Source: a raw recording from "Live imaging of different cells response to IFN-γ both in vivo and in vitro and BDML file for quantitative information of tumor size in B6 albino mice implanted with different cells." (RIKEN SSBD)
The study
Mouse tumour lines carry an interferon sensing probe. GAS or ISRE response elements drive an mCherry-Akaluc fusion; PGK drives nuclear Turquoise-GL as a reference, not shown here. Tumours were imaged in culture and in mice.

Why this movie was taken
It is one session of a B16F10 melanoma cohort filmed repeatedly (days 3 to 7 are listed) to follow probe signal in implanted tumours; the sessions are not independent replicates. Anaesthetised B6 albino mice lie in two rows, 6 days after subcutaneous implantation. Upper row: parental cells; lower row: Ifngr1-/- cells (knockout in the tumour cells, not the hosts). In each row GAS is left and ISRE right, probably three mice each (inferred). Left panel: lit reference image, in which strong luminescence can show. Right: Akaluc luminescence, black-red-yellow-white, square-root scale, baseline-subtracted, lightly smoothed, fixed contrast. 112 frames, 30 s apart, 0 to 55.7 min; frames 11-21 are black filler for an acquisition pause (4.5 to 10.7 min). AkaLumine-HCl (100 µL, 5 mM) was injected intraperitoneally at about 5 min, inferred to be in the pause; exact times per mouse are unknown. Brightness depends on substrate supply, tumour size and depth as well as reporter level. Nominally 500 µm per pixel, unverified.

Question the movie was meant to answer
Where and when does luminescence appear in each mouse, how does it change over the session, and does it differ between rows or reporters?

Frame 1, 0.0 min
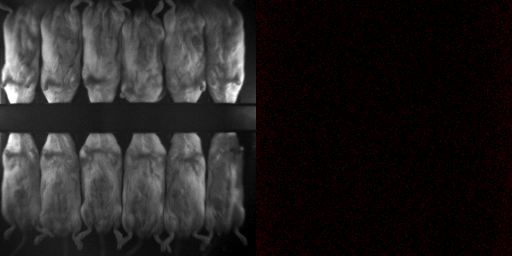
Each mouse carries a subcutaneous B16F10 melanoma whose cells report interferon signalling. Host T and NK cells are the usual sources of IFN-γ. It binds IFNGR1/IFNGR2 on tumour cells and activates JAK1/2, and phosphorylated STAT1 dimers then bind GAS elements. ISRE responds mainly to type I interferon through STAT1-STAT2-IRF9, and also to IFN-γ through induced IRF1. Either element here drives mCherry-Akaluc. Tumour cells lacking Ifngr1 should lose the IFN-γ input but can still hear type I interferon, and their hosts can still make and sense IFN-γ. The comparison therefore asks how much reporter activity needs IFN-γ reception by the tumour itself.

Akaluc emits only when it oxidises AkaLumine using ATP and oxygen, so the light also depends on substrate reaching living tumour cells through the blood. Over an hour, delivery and clearance will probably shape the curves more than new transcription.

At present the reporter has no substrate. All twelve mice lie still, heads toward the central bar, and the luminescence panel holds only scattered noise, with no focus over any animal in either row. This darkness gives the pre-injection background; it does not show that Akaluc is absent. Dark patches on some trunks could be pigmented tumours or just coat and shadow.

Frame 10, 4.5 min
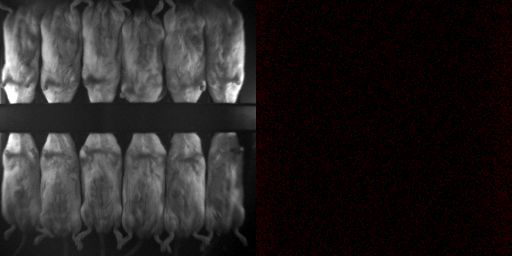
Nothing in the system visibly changed. Across 4.5 minutes no mouse in either row develops a luminescent focus, and the scattered noise never gathers over a trunk. Whatever Akaluc the tumours have built up over the preceding days stays silent without AkaLumine, so the pre-injection baseline is steady as well as dark. Neither genotype nor reporter starts with a detectable head start, and light that appears over an animal after the pause can be attributed to substrate arrival.

The mice keep their posture, as expected under stable anaesthesia, so later signals should be traceable to individual animals if they are returned to the same places after injection. The dark trunk patches also stay put, but fixed lighting on still animals would do the same, so they remain uncertain as tumours.

This is the last view before the pause. Injection probably falls within it, so the earliest substrate uptake may go unrecorded.

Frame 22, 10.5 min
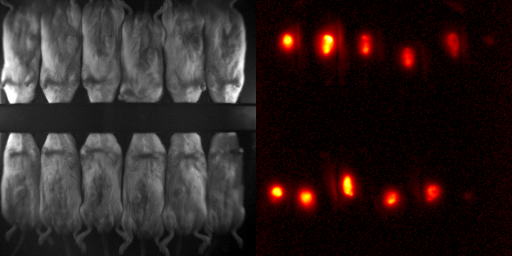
AkaLumine has now reached the tumours, and the Akaluc already in them is emitting. In the six-minute gap every mouse gains one compact trunk focus, five strong and one faint per row. That is too fast for new transcription and translation to explain much of it; the enzyme was made beforehand, and blood-borne substrate revealed it. Several foci are lobed, probably from uneven perfusion or patchy reporter expression. Faint streaks on neighbouring flanks are probably scattered light, not spread. Some dark patches left uncertain earlier coincide with foci, supporting tumours there.

Ifngr1-/- GAS tumours are as bright as parental ones, so this early light does not require IFN-γ reception by the tumour cells. Basal promoter activity or STAT1 activated by type I interferon could supply it.

Brightness tends to fall from the GAS to the ISRE side in both rows, and the faint animals are ISRE. Weaker reporter output, smaller tumours or later injection could explain this; the coming time courses may separate delivery delay from low Akaluc.

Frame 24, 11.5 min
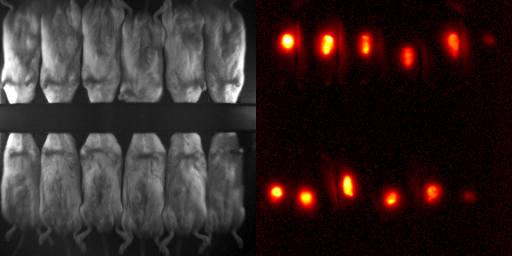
AkaLumine is still loading into nearly every tumour, though the mice are at different stages of delivery. In this one minute the second parental ISRE tumour brightens about fourfold, climbing in each 30-s step, and the first and third parental GAS tumours roughly double. The second parental GAS tumour gains only about 15% and is the one closest to its ceiling. The five strong Ifngr1-/- tumours also climb, the three GAS ones by nearly a third and the two ISRE ones by about 40 and 65%; the square-root display makes these gains look slight. The steepest climber brightens throughout while keeping its outline, as expected if substrate is reaching cells that already hold Akaluc. A minute is too short for new interferon-driven Akaluc to explain this.

The stagger probably reflects injection order and differing peritoneal absorption or tumour perfusion. In both rows the ISRE side gains proportionally faster than most of the GAS side, so part of the GAS-to-ISRE gradient noted earlier was delivery delay.

The faint ISRE animal in each row rises several-fold from almost nothing, so each holds some active Akaluc, but whether its weakness is delay or low output remains open. Ranking genotypes or reporters now would be premature.

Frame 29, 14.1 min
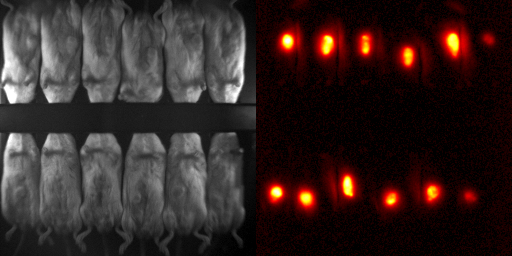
AkaLumine is still loading into the parental ISRE tumours, while the parental GAS tumours are at or past their peak. The second ISRE tumour rises about 2.6-fold and then slows, its total light now slightly above the brightest GAS tumour's; the first ISRE tumour doubles, its gain tapering. That decelerating rise fits existing Akaluc approaching a balance between substrate supply and clearance or consumption, and strengthens the view that delivery delay caused much of the parental GAS-to-ISRE gradient. The first parental GAS tumour has already lost about a tenth of its light and the second has turned over, whereas the third rises and then wavers.

The first ISRE tumour's two lobes brighten together without merging, so they probably reflect tumour shape or patchy living, expressing cells more than delayed filling of one region. The flank glow beside the second tumour rises with it, supporting scattered light.

The Ifngr1-/- tumours are loading too: four of the five strong ones gain about 15 to 25% and the second ISRE tumour about 55%, so both rows are in the same phase. Both faint ISRE tumours rise three- to fourfold, so delay contributes to their weakness. They remain far dimmer, and low Akaluc, small tumour mass or poor substrate delivery could explain the rest.

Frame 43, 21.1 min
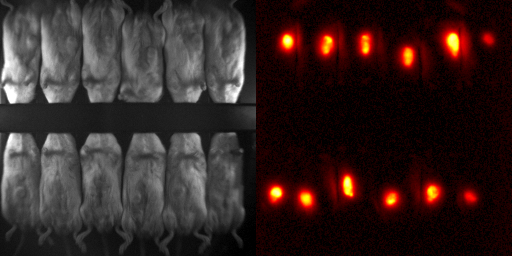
The tumours have passed from loading AkaLumine to one side or the other of individual peaks. The early loaders are already in decline: the second parental GAS tumour loses about a third of its light, and the first parental GAS and the second and third Ifngr1-/- GAS tumours lose about a fifth, so clearance and consumption now exceed supply there in both rows. Both strong parental ISRE tumours crest near 16 min and have given back little, with the second now the brightest animal in the field. The first Ifngr1-/- GAS and ISRE tumours likewise crest near 16 min and end close to where they began. In other work, intraperitoneal AkaLumine gave Akaluc signals that peaked from a few to about 15 min after injection, depending on where the cells lay [PMC8803776].

The third parental GAS tumour does something different. It swells to about 18 min, falls by roughly a quarter within 3 min, then starts back up, with all its lobes moving together. The lit outline of the mouse does not move, so a passing change in perfusion, oxygenation or breathing is more likely than posture.

The faint Ifngr1-/- ISRE tumour nearly doubles and the parental one gains about 70%, though it is levelling. Slow delivery therefore still contributes to their weakness, but both remain far dimmer. No consistent genotype difference has emerged.

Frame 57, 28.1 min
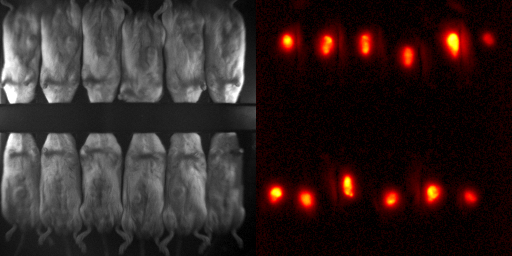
Clearance and consumption of AkaLumine now outrun supply in most tumours of both rows. The first parental GAS and first parental ISRE tumours lose about 40% of their light in seven minutes, and the second parental GAS tumour about a quarter. The four strong Ifngr1-/- tumours that had already crested lose about 20 to 30%, so the decline is shared and is not a parental response; the square-root scale makes it look gentler than it is. Foci keep their shapes and lobes, as expected if the same living cells are simply receiving less AkaLumine. Falling interferon signalling is a poor explanation, because tumours that cannot receive IFN-γ fade as well and existing Akaluc would probably outlast these minutes. Reduced perfusion under anaesthesia or loss of enzyme activity during turnover could contribute.

The third parental GAS tumour rises to a second crest near 24 min and falls again, so its output is waxing and waning about every six minutes on top of the decline.

Tumours that loaded late are holding longest. The second Ifngr1-/- ISRE tumour is nearly level, and the weakest Ifngr1-/- ISRE tumour still gains slightly, reaching its maximum near 26 min. The faint parental ISRE tumour has crested and begun to slip while far below its neighbours, so for it delay is losing ground to low Akaluc, small tumour mass or persistently poor delivery.

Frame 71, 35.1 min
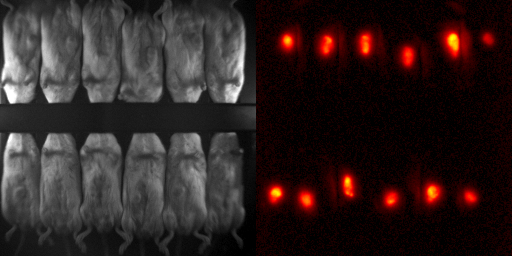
AkaLumine supply keeps falling behind clearance and consumption, and the decline is now strikingly uniform. All five strong Ifngr1-/- tumours and four of the five strong parental ones lose about 25 to 32% of their light in seven minutes. The second parental ISRE tumour, still the brightest in the field, is no exception. A proportional loss shared by both genotypes and both reporters fits substrate kinetics better than a change in signalling. The foci stay in place and keep their shapes, which argues against movement or sudden loss of perfusion of one region. The third Ifngr1-/- GAS tumour flickers from frame to frame as it fades and its lobes stand apart more clearly.

The third parental GAS tumour loses less overall because its slow swings continue, with another crest near 31 min and a trough near 34 min.

The weakest Ifngr1-/- ISRE tumour holds its level while everything else falls, so slow delivery still partly explains its lag. Its core is now nearly as bright as the first parental ISRE tumour's, although its total light is only a little over half as great. The faint parental ISRE tumour slips further and remains far dimmer, leaving low Akaluc, small mass or poor delivery.

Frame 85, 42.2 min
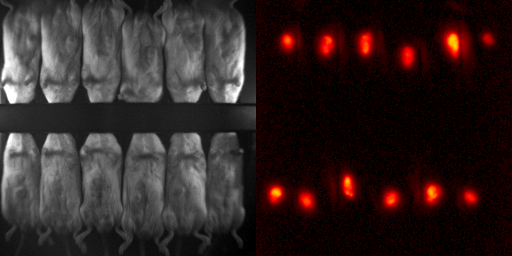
Clearance and consumption of AkaLumine still outpace supply in most tumours of both rows, but the animals no longer fade in step. The first parental GAS tumour loses about a third of its light, and the second parental GAS and the second and third Ifngr1-/- GAS tumours about a quarter each. The first parental ISRE tumour loses about a fifth, with a brief rise near 41 min. The second parental ISRE tumour drops about 10% early and then holds, remaining the brightest in the field, while the first Ifngr1-/- ISRE tumour does not fall at all and the second slips by less than a tenth. Because holders and faders occur in both genotypes, loss of light follows each animal's substrate delivery and clearance rather than a common change in interferon signalling.

The third parental GAS tumour passes another crest near 38 min and a trough near 41 min, still on its six-minute rhythm.

The weakest Ifngr1-/- ISRE tumour has stopped holding and slips by about a tenth, yet its core now matches that of the fading first parental ISRE tumour, which was far ahead of it early on. Ranking these animals therefore depends on the time chosen, so a single time point could mistake delivery kinetics for a genotype effect. The faint parental ISRE tumour stays low, with no late catch-up.

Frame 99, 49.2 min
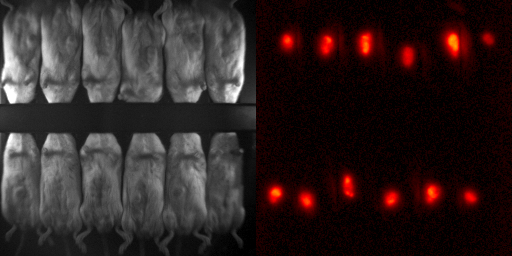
The shortfall of AkaLumine now reaches tumours that had been holding out, so Akaluc output declines in both genotypes. The second parental ISRE tumour, nearly level in the last interval, loses about a quarter of its light but remains the brightest in the field. The first parental ISRE tumour loses about a third.

Among the Ifngr1-/- animals, the third GAS tumour dims most, by about 40%, and both strong ISRE tumours lose 25 to 30%, including the first, which had just held. The second GAS tumour, one of the earliest to fade, is now flattening, as the tail of a clearance curve would. Even the weakest ISRE tumour slips by about 15%.

The second parental ISRE tumour's resistance was therefore a delay, consistent with its late loading. Fading in tumours that cannot receive IFN-γ again favours substrate kinetics over falling IFN-γ signalling.

The third parental GAS tumour ends level, but only because it is sampled near a crest: it peaks near 44 min, sinks by about a quarter by 46 min and recovers. Both its lobes swing together while the mouse lies still, which points to supply to the whole tumour, through perfusion, oxygen or breathing. In other tumours, rapid oxygen and flow cycles mostly recur 2 to 5 times an hour [PMC7793090], slower than this. The faint parental ISRE tumour stays low, still without late catch-up.

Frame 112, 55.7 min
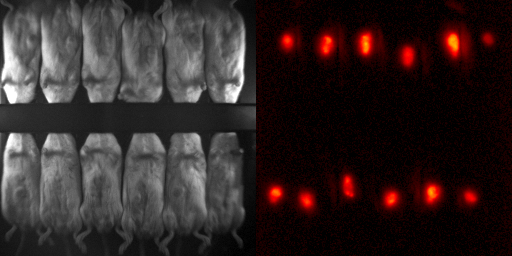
The late decline pauses and then reverses in tumours of both rows. The first and second strong parental ISRE tumours sink by about a quarter to near 53 min, then rise over the last two minutes by roughly 54 and 36%, ending a little brighter than they began. The third parental GAS tumour recovers most, by about 60%, but it is also on the upstroke of its own slow rhythm. Smaller rises occur in the other two parental GAS tumours, and in the Ifngr1-/- row both strong ISRE tumours gain about 17 and 28%. The first and second Ifngr1-/- GAS tumours and the faint parental ISRE tumour do not join in, so a global detector change is unlikely. A rebound shared across genotypes probably reflects perfusion, oxygenation or anaesthetic depth altering supply to existing Akaluc. In a firefly-luciferase xenograft, restoring blood flow brought light back within 2 min [PMC3723249], and new interferon-driven expression could hardly act so fast.

The faint parental ISRE tumour never caught up, favouring low Akaluc, small mass or persistently poor delivery over delay. At session end all twelve tumours still emit, most at about 15 to 60% of their own peaks, with no consistent genotype or reporter separation. Reporter activity at day 6 therefore does not require tumour IFNGR1, though without correction for tumour mass and delivery a partial IFN-γ contribution cannot be excluded.

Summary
Interferon-activated STATs drive Akaluc in implanted melanoma cells, and Akaluc emits when bloodstream-delivered AkaLumine meets ATP and oxygen in living tumour. Before injection (0 to 4.5 min) all twelve mice are dark. By 10.5 min each has one trunk focus, so the enzyme was almost certainly made beforehand. Loading is staggered in both rows: the first two parental GAS tumours peak near 12 to 13 min, most others between 13 and 18 min, and the second Ifngr1-/- ISRE tumour and both faint ISRE tumours between about 21 and 26 min. Tumours that load late also fade late. There is no broad shared plateau; early loaders are declining by 21 min, and from 21 to 49 min both genotypes lose light at similar proportional rates. The third parental GAS tumour swings up and down about every six minutes throughout. In the last two minutes tumours in both rows rebound. All twelve still emit at 55.7 min, at about 14 to 61% of their own peaks. Changes over these minutes probably follow substrate delivery, oxygen and metabolism; the Akaluc already present reflects reporter activity accumulated earlier.

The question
Partly answered. Where is clear: one focus per mouse, absent at 0 and 4.5 min and present in all twelve from 10.5 min. Onset is bracketed only by the pause, so arrival times and the earliest uptake are lost. The course is visible: staggered loading, individual peaks (about 12 to 26 min), then a substantial decline shared by both rows and a partial late rebound. Rows do not separate. Among Ifngr1-/- mice the three GAS peaks exceed the three ISRE peaks, but the parental row overlaps because its second ISRE tumour becomes the brightest of all, and Ifngr1-/- GAS and ISRE peaks overlap in the day 5 and day 7 sessions, so no reporter difference is established. Strong GAS light in Ifngr1-/- tumours shows that tumour IFNGR1 is not required for detectable output. A partial IFN-γ contribution remains open, because about three mice per group lack correction for tumour mass, depth and delivery.

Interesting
1. Ifngr1-/- GAS tumours emit strongly. Type I interferon, which also forms GAS-binding STAT1 dimers [PMC5985295], other STAT-activating cytokines such as IL-6, or promoter leak could drive them. The light is certain, its cause unknown. Test with Ifnar1/Ifngr1 double-knockout and minimal-promoter tumours, normalising to Turquoise-GL or tumour mass.

2. The weakest Ifngr1-/- ISRE tumour peaks last and by 42.2 min matches the first parental ISRE tumour at its core, though not in total light, whereas the weakest parental one never catches up. Slow absorption or poor perfusion could explain the first; low Akaluc or small mass, the second. The change in core rank is fairly secure, its causes are not. Test with intravenous substrate, a constitutive Akaluc control and perfusion imaging.

3. The third parental GAS tumour oscillates with crests at about 18, 24, 31, 38, 44 and 49 min, both lobes in step and the mouse motionless, while its neighbours fade smoothly. The mouse in the same position also swings on day 7, more slowly and strongly, though its identity is assumed. Fluctuating tumour blood flow is known in mice [PMC2033835], but dominant cycles are usually slower [PMC7793090], so breathing or anaesthetic depth is an alternative. The rhythm is secure, its cause unknown. Test with simultaneous pulse oximetry, respiration and laser Doppler recording.

